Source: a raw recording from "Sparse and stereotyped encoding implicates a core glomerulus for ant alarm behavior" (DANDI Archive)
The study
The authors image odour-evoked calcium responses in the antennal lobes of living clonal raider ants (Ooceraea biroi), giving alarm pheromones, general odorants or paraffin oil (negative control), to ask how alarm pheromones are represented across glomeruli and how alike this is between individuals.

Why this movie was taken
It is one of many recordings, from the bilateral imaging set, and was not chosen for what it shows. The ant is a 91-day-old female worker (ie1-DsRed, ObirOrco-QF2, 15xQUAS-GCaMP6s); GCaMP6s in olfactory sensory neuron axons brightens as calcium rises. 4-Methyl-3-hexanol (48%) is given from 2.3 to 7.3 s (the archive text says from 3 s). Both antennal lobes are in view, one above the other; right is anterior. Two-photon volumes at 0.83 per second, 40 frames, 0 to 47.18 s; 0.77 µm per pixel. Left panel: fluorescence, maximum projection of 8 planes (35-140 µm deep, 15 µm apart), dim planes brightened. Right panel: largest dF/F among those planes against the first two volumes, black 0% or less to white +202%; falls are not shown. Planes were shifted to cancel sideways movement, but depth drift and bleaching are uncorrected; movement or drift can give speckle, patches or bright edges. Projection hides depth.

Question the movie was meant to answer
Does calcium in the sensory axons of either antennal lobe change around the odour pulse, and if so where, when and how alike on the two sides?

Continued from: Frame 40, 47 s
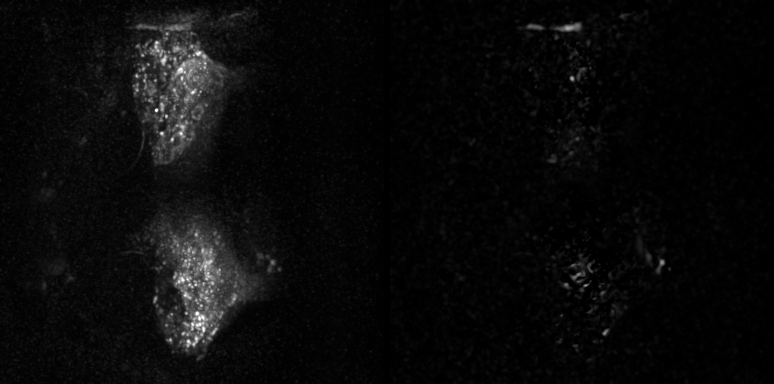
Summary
Olfactory sensory neurons carry odour information from each antenna to glomeruli in the antennal lobe on their own side, and GCaMP6s reports calcium in their axons. Both lobes were quiet for the first two volumes. From about 2 s the brain moved in depth, as it also does with paraffin oil, so the earliest signals could not be separated from displacement. From about 5 to 6 s, sensory terminals at one anterior-lateral site in each lobe gained calcium, forming compact signals about 12 µm across that peaked near 156% at 8 to 10 s. Weaker sites rose with them: a chain along the first lobe's anterior margin, and a pair and a compact medial-posterior patch in the second. The main pair then faded slowly, halving in roughly 10 to 12 s, with movement adding wobbles. It was near half strength at 22 s, under a quarter at 31 s and not identifiable by 44 s. Most of the neuropil showed no comparably stable signal. The brain was repeatedly displaced and sprang back, notably around 24, 33 to 35 and 44 to 45 s; muscle contraction is a likely cause but is not shown. The first lobe's medial cluster and the second lobe's central spot changed with these displacements and also flare with paraffin oil, so they are doubtful responses.

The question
Yes, probably. Calcium rises in a few anterior and medial glomeruli of both lobes late in the pulse, first clear of the speckle at 6 s on both sides. The two anterior-lateral signals reach the same strength at 8 s, the second lobe slightly ahead on the way up, and decline at a similar pace. Their mirrored places, independence from the moving tissue outside the lobes and persistence through the steadier 15 to 16 s point to calcium. In the same ant, a second presentation of this odour raises the same sites with similar size and timing, and paraffin oil leaves the anterior-lateral pair within 15% of baseline. A different ant given this odour also shows a strong, mirrored, slowly fading anterior pair. The sides are alike in the main pair; the weaker sites match less clearly. The exact onset is blurred by movement from 2 s. A two-volume baseline, hidden falls, projection and the lack of other odours in these trials prevent a firm answer about odour specificity or glomerular identity.

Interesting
1. The anterior-lateral signals outlast the pulse by some 25 s. Lingering odour, prolonged firing or slow calcium clearance in the terminals could sustain them. I am fairly confident that this is calcium and not a depth offset, because it recurs with the odour and not with paraffin oil; I am unsure which process prolongs it. Measuring odour at the antenna and giving briefer or weaker pulses would test this.

2. The two lobes' main sites rise together to within one volume, about 1.2 s. The second lobe's small lead at 6 to 7 s could reflect unequal odour delivery to the antennae, different sensory drive, movement or the depths at which the volume was sampled. My confidence in a true lead is low. Swapping the delivery side, repeating trials and imaging fewer planes faster would tell.

3. Brain movement became visible close to odour onset and recurred long afterwards. Because similar movement starts at the same moment with paraffin oil, it is unlikely to be an alarm response to this odour alone; the switch of air, spontaneous contraction or the use of the first two volumes as baseline could explain the timing. Filming the antennae and mouthparts, with muscle recordings, during odour, air and no-stimulus trials would separate these.

